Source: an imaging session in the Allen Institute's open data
# One familiar picture lets a patch of VIP cells escape suppression

A mouse runs on a disc while eight photographs it knows well flash in front of it. Seven of them keep the VIP interneurons in a patch of its primary visual cortex fairly quiet. The eighth does little at first. But as it repeats, the cells climb together over about three seconds to three times their usual level, and they stay there until another picture takes its place. Of 39 cells, 35 are most active during this same picture.

VIP cells are best known for signalling running and arousal. In this patch of cortex, what is on the screen largely decides how much of that signal appears. The animal's state in turn shapes which VIP cells take part: a missing flash recruits one mix of cells when the mouse runs and a different mix when it rests.

## The circuit and the experiment

VIP cells are inhibitory neurons named after the vasoactive intestinal peptide they make. Other work has shown that they mainly inhibit somatostatin (SST) interneurons, which inhibit pyramidal cells. Active VIP cells can therefore lift inhibition from the cortex. Running excites them, partly through acetylcholine (Fu and colleagues, 2014). SST cells inhibit them in return, and the two types have opposite tastes: SST cells favour high contrast, which suppresses VIP cells (Millman and colleagues, 2020).

The 39 cells described here lay 175 µm deep, in layer 2/3, within a field of about 350 by 400 µm. They belonged to one adult male mouse and were imaged 31 times a second with the calcium indicator GCaMP6f. Activity is given as ΔF/F, the fractional rise of fluorescence above a cell's quiet level.

The mouse had been trained to report picture changes and had seen these pictures in 17 earlier sessions. On this day it only watched, with no rewards. For an hour, a picture appeared for a quarter of a second every 0.75 s, with grey in between. Each picture repeated in a sequence of typically 12 flashes before changing. There were 355 changes, and 172 flashes were left out. Five minutes of plain grey came before and after, and ten showings of a 30-second film closed the session. The mouse spent 47% of the hour running and 47% still, in alternating bouts. Its pupil widened whenever it ran, so running here includes the arousal that comes with it.

## The screen holds back most of the effect of running

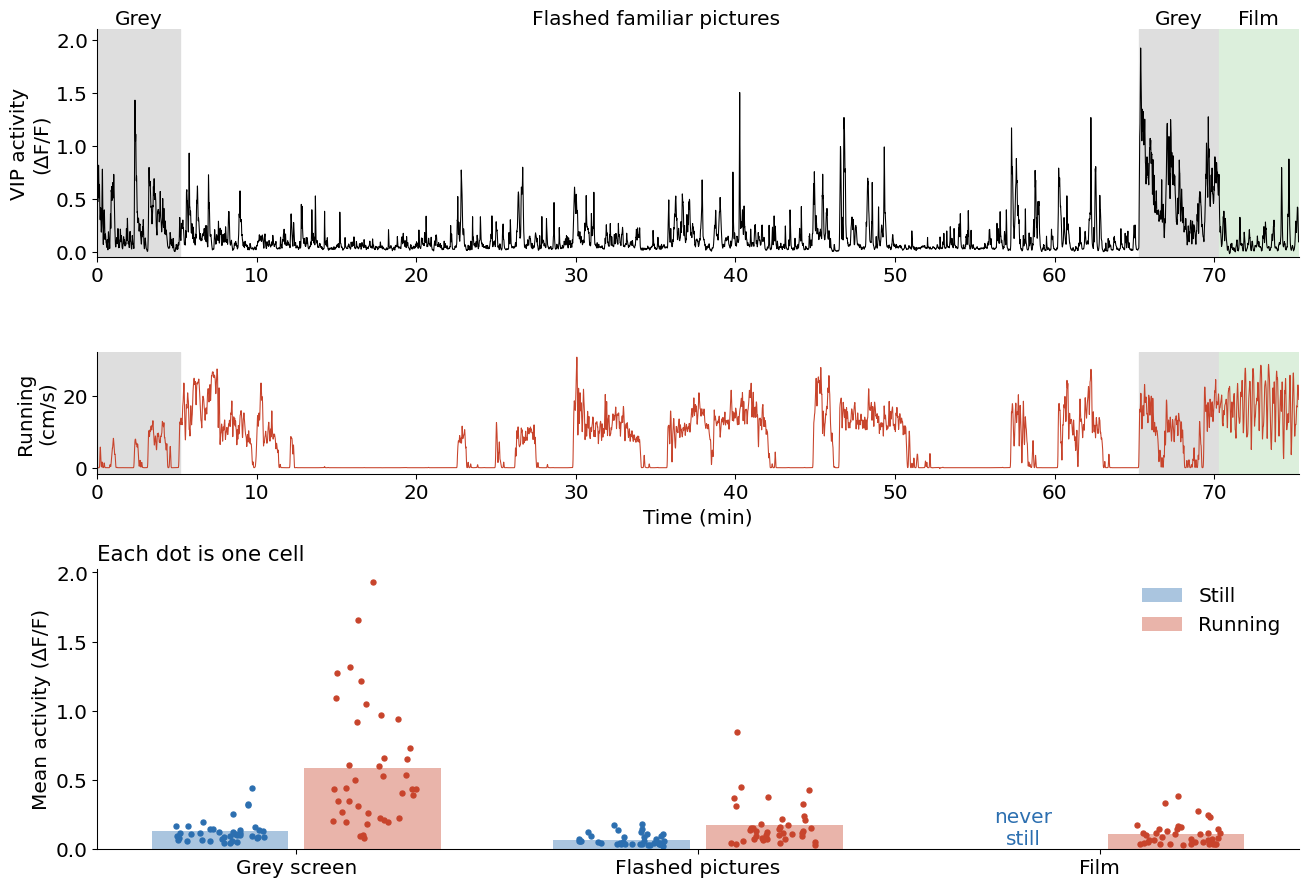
The cells were most active when there was nothing to see. On the grey screen (shaded grey above), running raised their mean activity from 0.13 to 0.59. During flashed pictures it raised activity only from 0.07 to 0.17. The pictures thus removed about three quarters of the increase that came with running, although they were on the screen only a third of the time. Every one of the 39 cells was less active when the mouse ran in front of pictures than when it ran in front of grey.

Differences in pace or arousal do not account for this. At similar running speeds and pupil sizes, activity was 0.73 on grey and 0.22 during flashes. Nor was the signal fading over the session. The grey period after the flashes gave more activity during running than the one before them, 0.67 against 0.42.

Activity did wane within a run. During flashes it averaged 0.25 in a bout's first 40 s and 0.14 beyond 90 s, falling in all five long bouts. Grey still gave far more, 0.65, in those first 40 s. The film gave only 0.11, but it began a minute into an unbroken run, so it need not have suppressed the cells more than the flashes did.

The probable mechanism of the suppression is inhibition driven by the image. A large, patterned stimulus should recruit SST cells, which would oppose the excitation that VIP cells receive during running. SST cells were not recorded here, so this is an inference from other work.

## Nearly all the cells favour the same picture

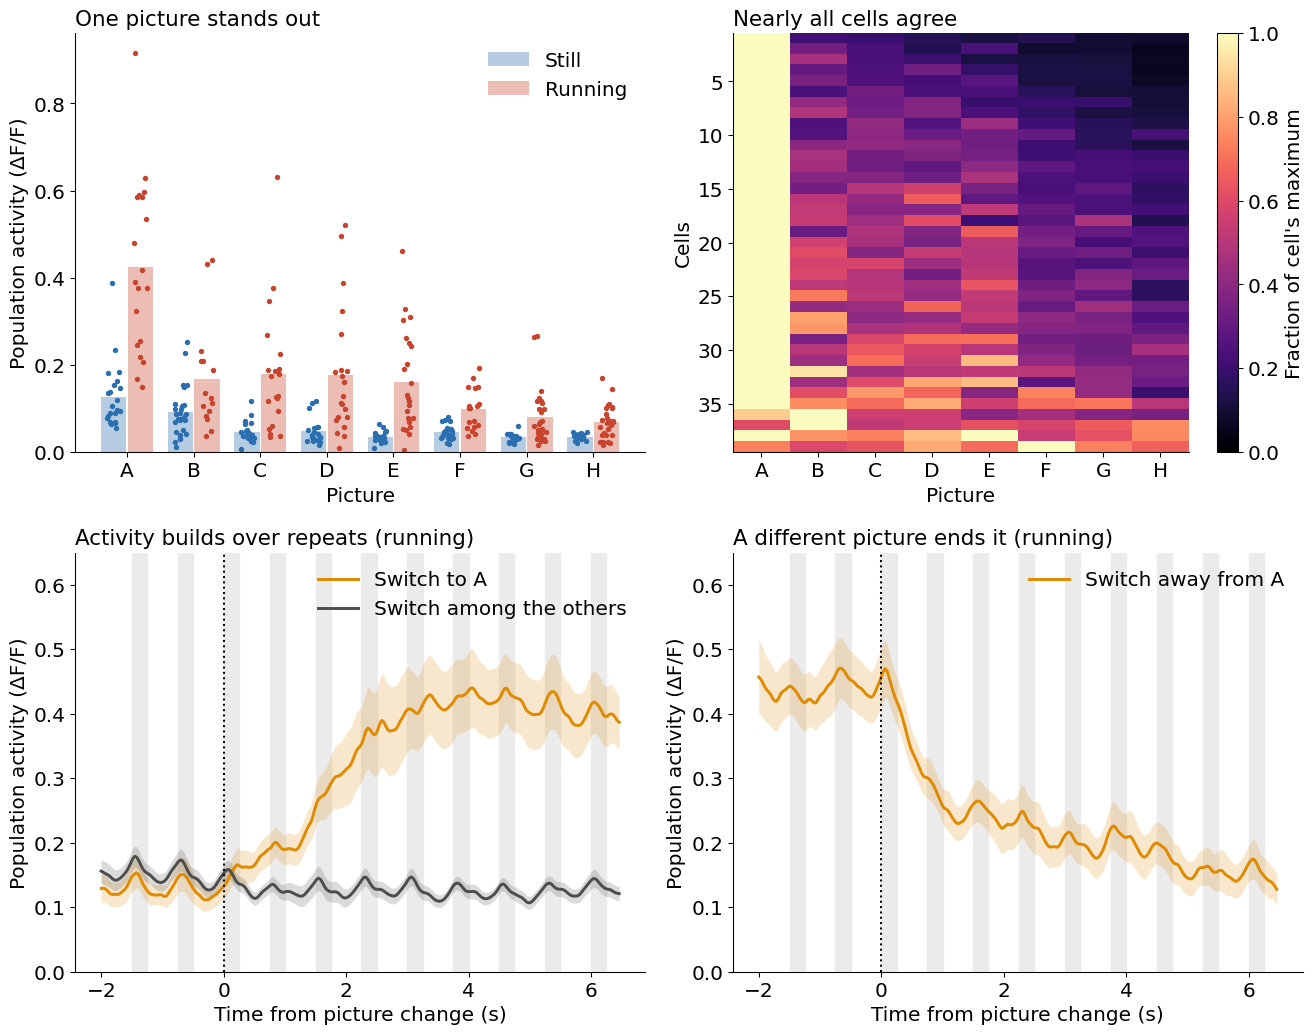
The pictures are lettered here from A to H, in order of the activity that accompanied them (A is number 62 in the Allen Institute's collection). In the upper left panel each dot is one sequence, measured from its fourth flash onward. During running, the population averaged 0.42 with picture A, 0.13 across the other seven, and only 0.07 with picture H. The choice of picture therefore moved VIP activity sixfold. At rest, A led again, with 0.13 against 0.05 for the others. A resting mouse watching A had more VIP activity than a running mouse watching H.

Picture identity affected 36 of the 39 cells, and they largely agreed. Picture A came first in 35 cells and H came last in 28. Cells that fluctuate together will agree somewhat by chance, but shuffling the pictures typically gave 18 cells a common favourite, and reached 35 in only 0.5% of shuffles. A was the favourite of 30 cells in the first half hour and 36 in the second.

The mouse did not run faster for A: it averaged 11 cm/s, against 13 for the other pictures. Gaze and brain movement did not differ detectably. The pupil was about 5% wider during running with A, but a nearly threefold gap remained among sequences that all had wide pupils. It also remained after removing the glow of the surrounding tissue. On held-out sequences, running and pupil together predicted 16% of the variation in population activity, and picture identity predicted 19%. Both together, with running allowed to amplify each picture differently, predicted 53%.

The cells were not exact copies of one another. Their joint pattern identified the picture in about half of held-out sequences, where chance is one in eight. Their average level together with running state managed only one in five.

Picture A brought the population back to roughly its grey-screen level. The two were equal at rest, and during running A matched the first grey period, though not the second. The simplest reading is that A is the picture that suppresses these cells least. My guess is that it places little contrast on the part of the visual field that this patch serves, so that another patch would have another favourite. Faint moving gratings can also excite VIP cells (Millman and colleagues, 2020), so excitation may contribute. The pictures themselves were not available to test this.

## The escape builds over several flashes

Picture A did not evoke a brisk response. After a switch to A during running, activity changed little for the first second, reached half its final rise at 1.6 s, and levelled off after about 3 s (lower left panel above; grey bars mark flashes). It averaged 0.18 over the first two flashes and 0.44 over the fifth to eighth. It rose in all 16 running sequences that allowed this comparison. The other pictures, taken together, showed no such growth, going from 0.14 to 0.13.

Calcium signals accumulate, which could mimic a build-up. However, firing inferred from the fast rises in calcium also grew fourfold during running. At rest the evidence for A is weaker: fluorescence rose from 0.08 to 0.12, but inferred firing did not rise. Picture B had a small build-up of its own at rest, from 0.05 to 0.10, and there inferred firing rose too.

The way down from A was quicker. The first flash of a different picture cut inferred firing by about 60%, and fluorescence was halfway back in 0.9 s. Picture changes in general did not excite the population. Inferred firing was about 40% lower in the cycle after a change than in the cycle before, even when A was not involved, and hardly any cell showed an increase in fluorescence. The event that this mouse had been trained to detect briefly quietened its VIP cells.

VIP cells are known to grow more active over seconds of continuous stimulation with gratings (Heintz and colleagues, 2022). Here a similar growth survived half-second gaps and was large for just one natural picture. A plausible mechanism is that the inhibition evoked by a picture adapts as it repeats. If that inhibition is weak to begin with, VIP cells start to fire, inhibit their SST rivals and so free themselves further. A new picture would recruit unadapted inputs and restore the suppression at once.

## A missing flash lets the usual ramp run on

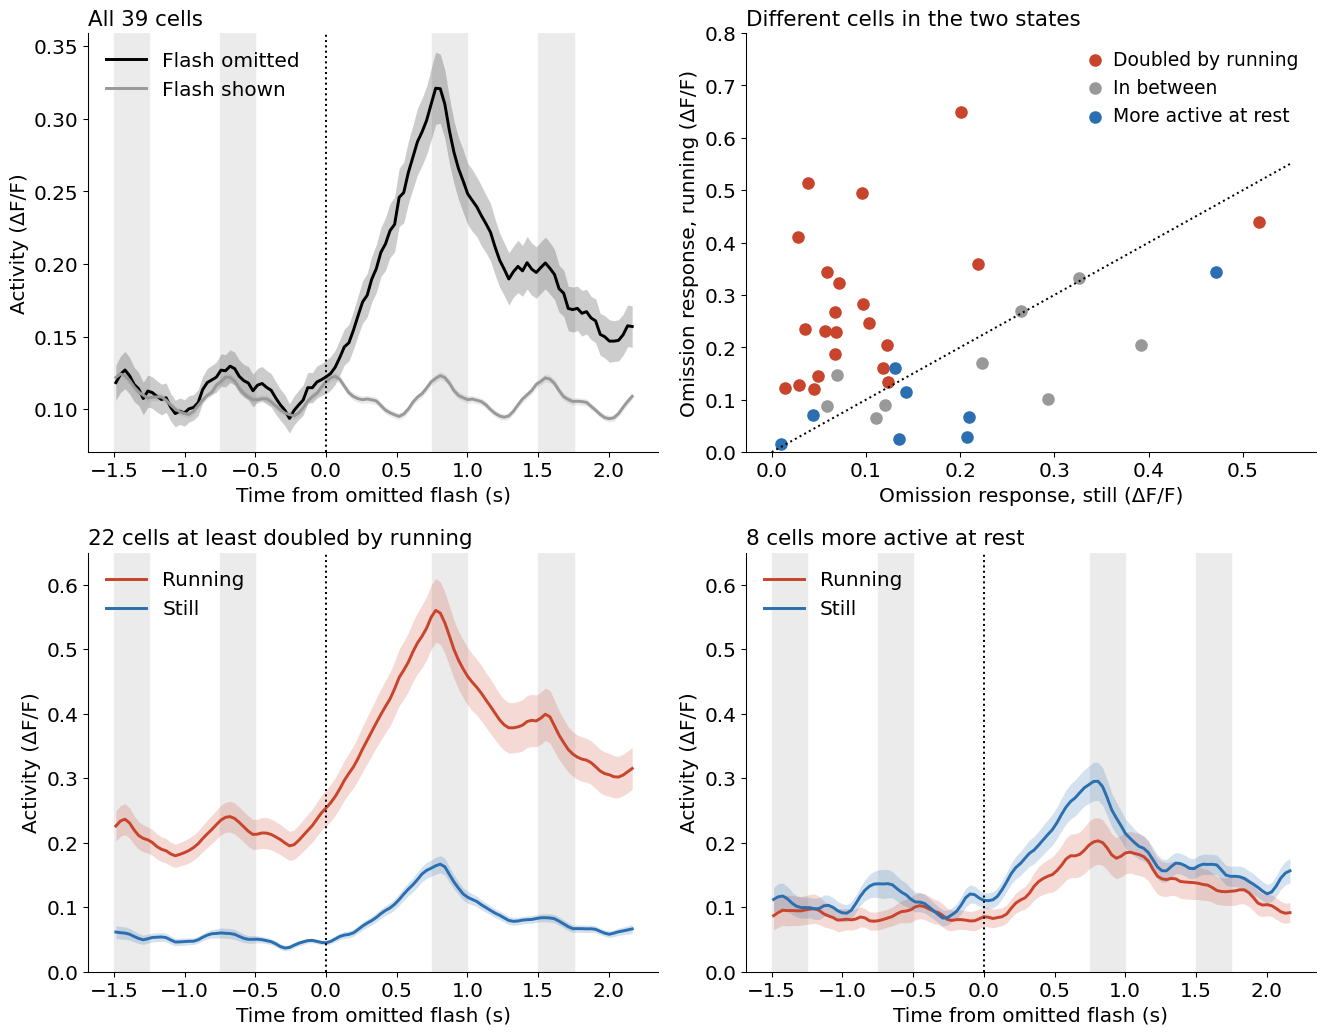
With familiar pictures, VIP cells are known to ramp up between flashes, and further when a flash is omitted (Garrett and colleagues, 2020). These cells did so without any task or reward. In 37 of them, activity began to rise about 0.23 s before each flash and turned down within about 0.1 s of its onset. This ripple was small, about 0.02. When a flash was missing, 38 cells kept climbing, by 0.17 on average. They peaked at 0.78 s, just as the next picture arrived (upper left panel).

There was no jump at the moment the picture was due, which fits recovery from suppression. Electrical recordings in the same task led to a similar conclusion (Nitzan and Buzsáki, 2025). The ramp did become two to three times steeper, though. A firing threshold could produce that, but so could an added signal of surprise, and this session cannot separate the two.

As an alarm, the response was unreliable. Only 56% of omissions produced a rise larger than that in 95% of ordinary cycles. The weakest tenth gave essentially nothing, while the strongest tenth exceeded 0.40. One result may not fit a single brake of varying strength: omission responses were largest during picture D (0.39), and not A (0.19). Two huge responses inflated D's average, however, and differences between pictures were only marginally reliable (p = 0.04).

## Running changes which cells answer

The average omission response was moderately larger during running than at rest, 0.22 against 0.14. That average hides a reshuffling of the cells (upper right panel above). Within one state, the pattern of strong and weak responders was very repeatable: separate halves of the trials correlated at 0.88 during running and 0.93 at rest. Across states the correlation was only 0.22. The mix of cells answering a single omission, regardless of overall size, revealed whether the mouse was running in 87% of held-out cases.

A cell's behaviour during ordinary flashes predicted its role. Running at least doubled the activity of 22 cells, and their omission response rose from 0.10 at rest to 0.28 during running. Eight other cells were more active at rest, three of them clearly so, and the group's omission response fell from 0.17 to 0.10 when the mouse ran. Nine cells lay between, so these may be the ends of a continuum. The shift was lopsided: running reliably strengthened the omission response in 18 individual cells and reliably weakened it in three.

Each cell's relation to running was stable, correlating at 0.97 between the two half hours, and the different kinds were intermingled. The eight cells that leaned towards rest were probably not just slipping out of focus as the mouse moved, because on the grey screen running raised their mean activity from 0.09 to 0.24.

Timing differed less clearly. Cells reached half of their omission response between 0.23 and 0.45 s after the missing flash, with no reliable difference between running and rest. Their order was only weakly repeatable within either state (correlations of about 0.3).

One possible explanation for the changing mix is that VIP cells differ in how much excitation running gives them. Other work shows that running also strengthens SST responses to large stimuli (Dipoppa and colleagues, 2018). A weakly excited VIP cell could then gain from running on a blank screen and lose from it during pictures. Whether these differences correspond to molecular subtypes is unknown.

## Rare, shared bursts resemble activity on a blank screen

The population was sparse in time, but its large bursts drew in most cells. For about half of the hour of flashes, at most one cell was clearly above its noise. For about 7% of the hour, 20 or more were. Shifting the cells' records against one another made the quiet state rare and abolished the crowded one. The busiest 5% of seconds held 58% of all inferred firing. The median cell produced about 3 detectable calcium events a minute during flashes and 13 on grey, although small events will have been missed.

The hour contained about 70 large bursts, in which the population mean passed 0.4. A typical burst lasted 2 s and involved 28 cells. Omissions accounted for 29 of them, picture A for another 20, and the start of a running bout for 6. These three circumstances covered 23% of the time and 79% of the bursts.

The same coordination existed without any stimulus. On grey, pairs of cells correlated at 0.46 on average, and still at 0.35 after allowing for running, pupil and brain movement. Pairs that were closely coupled on grey were also closely coupled during flashes (correlation 0.80). The cells most active during running on grey were the ones recruited, during running, by picture A (0.82) and by omissions (0.87). Part of that likeness arises because some cells always give larger signals; allowing for this leaves 0.48 and 0.61. Omissions at rest recruited an unrelated pattern (0.00).

Coordination was also more local at rest. During flashes, cells within 75 µm of each other then correlated at 0.48, against 0.30 for cells more than 250 µm apart. During running the values were 0.52 and 0.47. This suggests that local inputs group the cells at rest, whereas running adds a widespread drive. In a running mouse, picture A and an omission may both uncover the activity that the cells would have shown on a blank screen.

## A film separates VIP activity from running speed

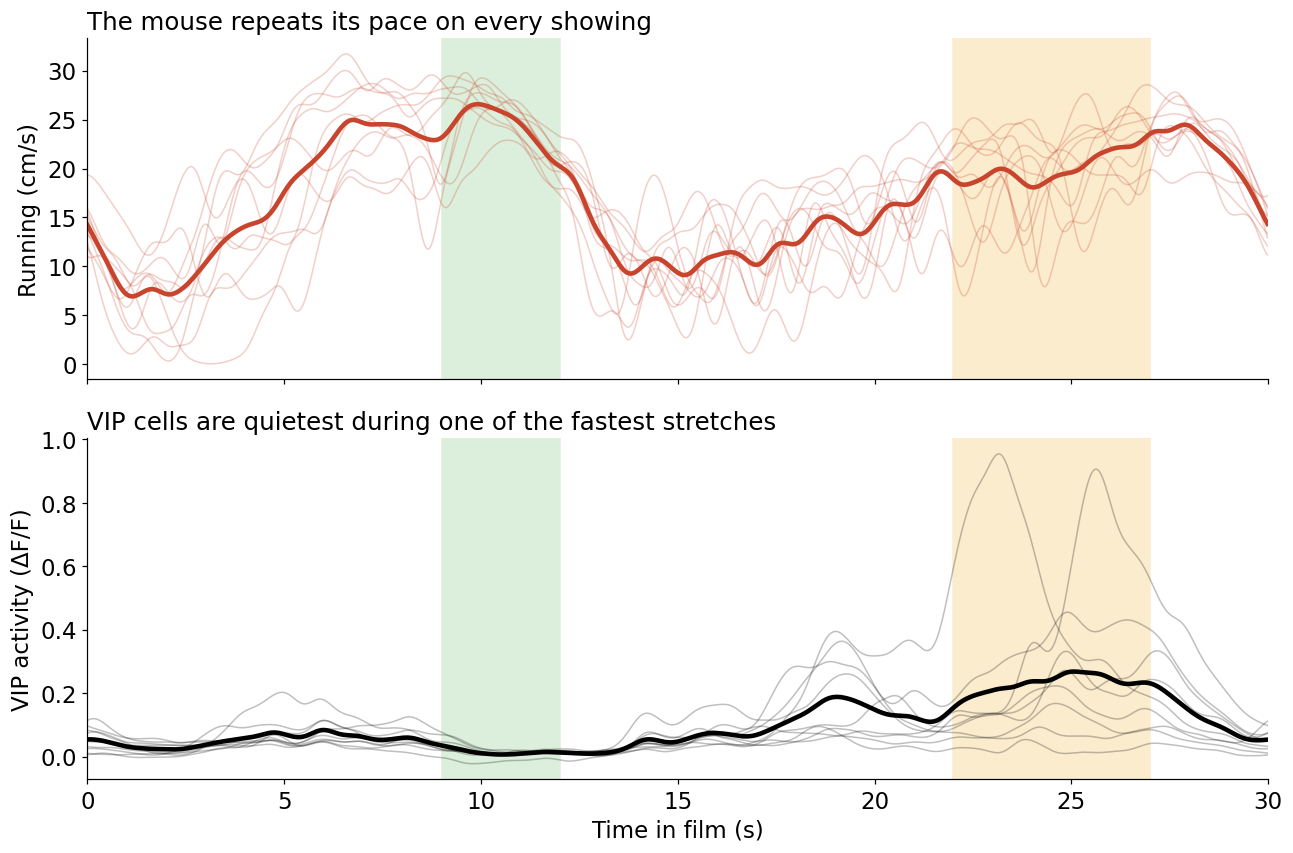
The film provided an unplanned test. The mouse ran throughout, speeding up and slowing down at the same moments on each showing, between about 7 and 27 cm/s on average. Its speed profiles correlated at 0.66 between showings. VIP activity also repeated, at 0.46. That value and the lower panel leave out the first showing, which began with activity left over from the grey screen. Randomly shifted showings never exceeded 0.29 for either measure.

Yet the cells did not follow the legs. Their moment-to-moment correlation with speed was about 0.6 on grey, 0.41 during flashes and 0.01 during the film. Part of this fall reflects the absence of rest during the film: counting only time spent running, the first two values were 0.43 and 0.17. But one stretch is hard to explain that way. From 9 to 12 s (green band) the mouse ran at 25 cm/s and the population was almost silent, at 0.02. From 22 to 27 s (orange band) it ran at 20 cm/s and activity averaged 0.23, growing from 0.03 on the second showing to about 0.45 over the last three. The difference had the same sign in all ten showings and in 38 cells.

Some scenes probably suppress this patch strongly enough to cancel the drive from running altogether. Arousal cannot be excluded here, because VIP activity still correlated with pupil size (about 0.5), which also responds to scene brightness. The pupil was about 7% wider in the active stretch, but could be tracked for only an eighth of it.

## What this means for the circuit

This session shows that, in one patch of one mouse, the identity of a familiar picture mattered about as much to VIP cells as the animal's state, and that the two influences amplified each other. It also shows that a similar-looking population response can come from different mixes of cells in different states.

The interpretation is that running supplies the drive and the local image sets how much gets through. If so, VIP cells would lift inhibition mainly where and when a moving animal's view provides weak input for several seconds, which is where extra sensitivity would be useful. That remains a hypothesis, since neither SST nor pyramidal cells were observed. It makes a direct prediction: SST cells in this same patch should respond least to picture A, and less with each repeat.

